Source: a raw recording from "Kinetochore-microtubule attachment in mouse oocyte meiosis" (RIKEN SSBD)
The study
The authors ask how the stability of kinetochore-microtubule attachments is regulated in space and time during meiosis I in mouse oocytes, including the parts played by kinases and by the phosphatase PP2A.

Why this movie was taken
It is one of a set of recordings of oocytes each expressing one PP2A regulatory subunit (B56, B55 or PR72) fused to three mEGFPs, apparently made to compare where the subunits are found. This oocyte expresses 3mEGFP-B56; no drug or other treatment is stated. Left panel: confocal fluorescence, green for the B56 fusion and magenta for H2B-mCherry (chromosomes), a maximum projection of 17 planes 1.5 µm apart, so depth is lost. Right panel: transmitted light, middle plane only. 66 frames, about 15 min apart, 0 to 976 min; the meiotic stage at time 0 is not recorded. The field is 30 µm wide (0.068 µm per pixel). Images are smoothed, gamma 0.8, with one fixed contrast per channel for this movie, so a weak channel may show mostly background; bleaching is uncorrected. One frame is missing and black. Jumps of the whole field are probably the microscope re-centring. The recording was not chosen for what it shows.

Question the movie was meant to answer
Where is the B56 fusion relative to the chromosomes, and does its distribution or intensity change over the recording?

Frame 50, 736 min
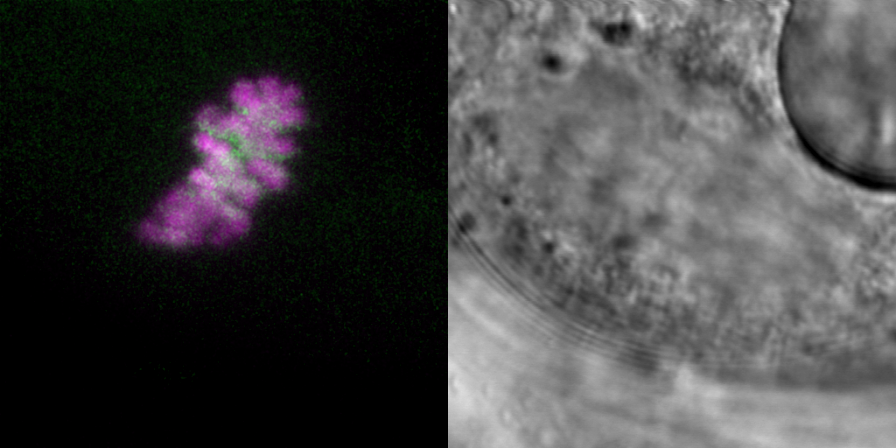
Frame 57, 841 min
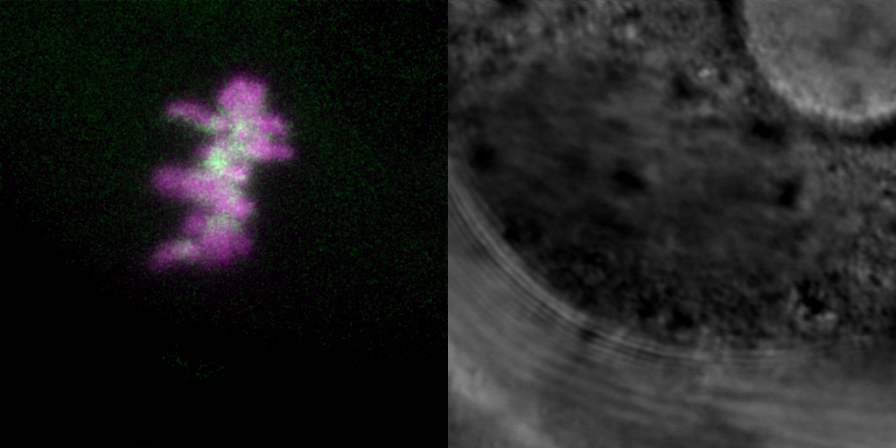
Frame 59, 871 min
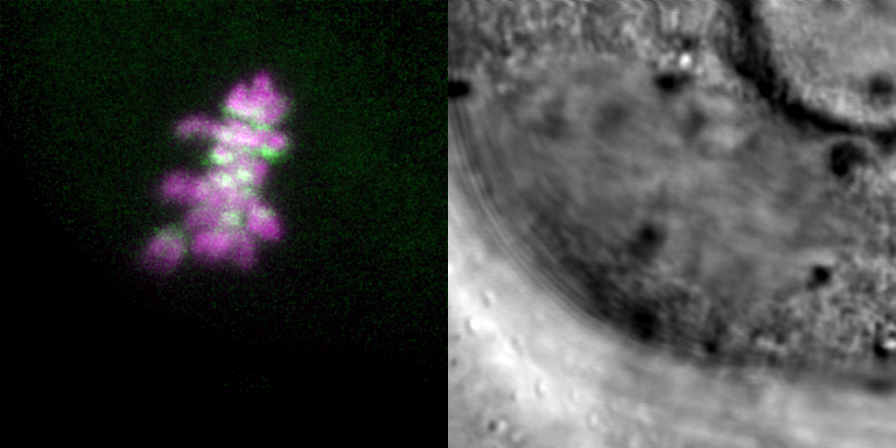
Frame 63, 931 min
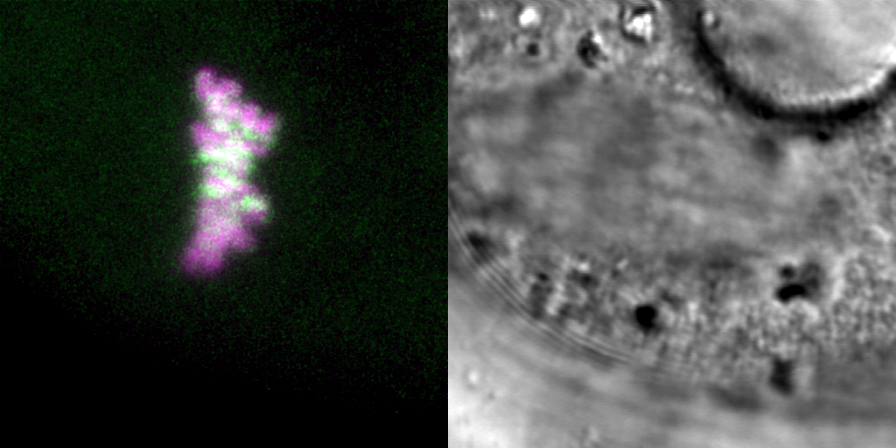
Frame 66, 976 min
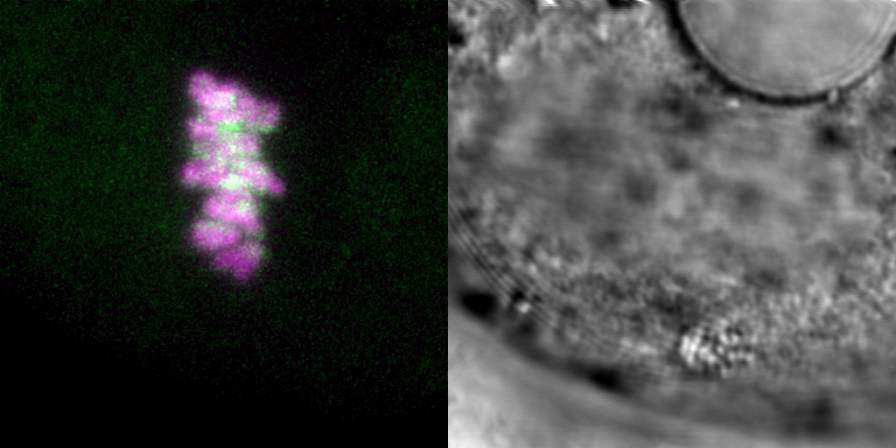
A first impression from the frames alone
Single chromosomes leave the arrested plate and return, twice. Seen: a rod swings out by 751 min, is about 5 µm from the midline at 766 and aligned by 811. Another body protrudes at 841, looks nearly detached at 871 and is back at the plate end by 916. At 766 min B56 sits mainly in the half facing the plate. Inference: attachments are probably lost or unbalanced and then corrected during arrest, with B56 kept on the straying chromosome. Whether both excursions involve the same chromosome is unknown. Arm swinging or plate rotation could mimic part of this.

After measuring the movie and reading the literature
One chromosome briefly off the egg's chromosome plate
In one mouse egg waiting at the second meiotic division, a chromosome-sized body moved clear of the row of aligned chromosomes and was no longer separate about 45 minutes later; why it moved was not tested.

The tests that would settle the cause could not be run: no kinetochore or microtubule label, no raw z planes, no low-light or uninjected control. What follows is movement seen in projection, clean in one egg.

After the first meiotic division a mouse egg lines up its chromosomes again and waits for fertilisation. Here the plate forms by about 600 min. At 751 min a rod projects from the end nearest the cortex. At 766 min it stands apart, with a gap at all three thresholds, in 1 of 26 imaged plate frames. Its centroid is 4.2-4.4 µm from the midline and its inner edge 2.7 µm out. At 781 and 796 min it still projects but is not separate to the detector; at 811 it has merged. Its H2B content, 433, matches three isolated chromosomes (374-456), although two bodies in the polar-body corner read 213-217.

B56 travels with it. The plate-facing half is greener, but H2B is brighter there too, and the green centroid is no nearer the plate than the H2B centroid. The B56 peak is 3.6 µm out at 766 but 2.0-2.1 µm at 781-796. If it marks the centromere, which is inference, the centromere was well off the equator in one frame.

The second event is weaker: the preceding frame is black, the body at 871 min lies within the plate's 3.6 µm half-width, and it separates at one threshold. Arm swing could explain it.

Projection or plate turning could produce part of this. The axis turns 18 degrees between 751 and 766 min while the boxed body moves only about 1.1 µm. From 736 the net turn is 5 degrees with a larger outward shift, but the body's identity at 736 is uncertain. Rigid turning should not open a gap. A depth effect cannot be excluded.

Of four other eggs with a plate, none shows a body separate at all thresholds; three show weaker ones, including both B55 eggs, some during or soon after congression. So recurrence is suggestive only and not specific to B56.

The nearest paper opened, PMC6680117, reports stable metaphase II positions with a maximum centromere distance of 1.9 ± 0.6 µm. PMC11442388 reports oscillating or realigning single chromatids, and whole chromosomes misaligned by inhibitors. What remains new is one apparent whole-chromosome departure and rejoining without drug, hours into arrest. The source paper could not be opened. Attachment loss and correction are untested.

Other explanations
(a) Arm swing with the centromere near the equator: 20% for excursion 1, 40% for excursion 2. For: other rods protrude at 826-871 min; B56 peak only 2.0-2.1 µm out at 781-796. Against: the gap and 3.6 µm B56 peak at 766.
(b) Plate turning or bending, or projection of a body at another depth: 15% as sole cause, probably contributory. For: the fitted axis turns 18 degrees from 751 to 766 while the boxed body moves about 1.1 µm relative to the plate centre. Against: 736 to 766 nets 5 degrees while the boxed centroid goes from 1.9 to 4.4 µm, though body identity at 736 is not certain; and rigid turning should not open a gap (inference).
(c) Prematurely separated single chromatid: 10%. For: reported to oscillate. Against: H2B content near one dyad, with few references.
(d) Light damage, ageing in culture or over-expression as upstream cause: compatible with the main account and not testable here. Weaker bodies in both B55 eggs argue against B56 alone.
(e) Noise or spliced frame: below 2%; seen in both colours and in consecutive frames.

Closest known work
Nearest: PMC6680117 (opened), live 3D mouse meiosis II. Same: H2B-mCherry live oocytes; over 20% merotelic/lateral attachments at metaphase II. Differs: centromeres tracked after release from arrest, reported stable, maximum distance 1.9 ± 0.6 µm from the equator, aberrant attachments not corrected before anaphase. Our B56 peak exceeds this at 766 and 871 but not at 781-796, and compares a projected proxy with 3D centromeres.
PMC11442388 (opened): Aurora B/C pools maintain metaphase II alignment. Same: departure and realignment at metaphase II. Differs: Sycp3 knockout single chromatids, or whole chromosomes after Aurora B/C or haspin inhibition; first 1.5-2 h of arrest or 2 h after drug.
Left as new: one apparent whole-chromosome departure and rejoining without drug, hours into arrest, in one egg.
Abstracts only: PMC4925822 and PMC5503559 (spindle defects in ageing oocytes); PMC11423871 (repulsion perpendicular to the spindle axis, a different direction).

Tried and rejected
Whole-plate extremes did not single out the events: 4.5-5.1 µm also occurs at 631-691 min because aligned rods span the plate. Component detection was used instead; it finds the body at all thresholds in one frame only. Single-chromatid size test disfavoured it, with two dimmer polar-body-corner references against. Plate turning tested and judged insufficient alone, with body identity uncertain. B56 bias: halves favour the plate side, centroids do not. No duplicated frames; differences run 12-22 apart from frames touching the dim frame 57 or the black frame 58. L8/L9 distances failed on an empty region. Whether both excursions involve one chromosome is unknown.

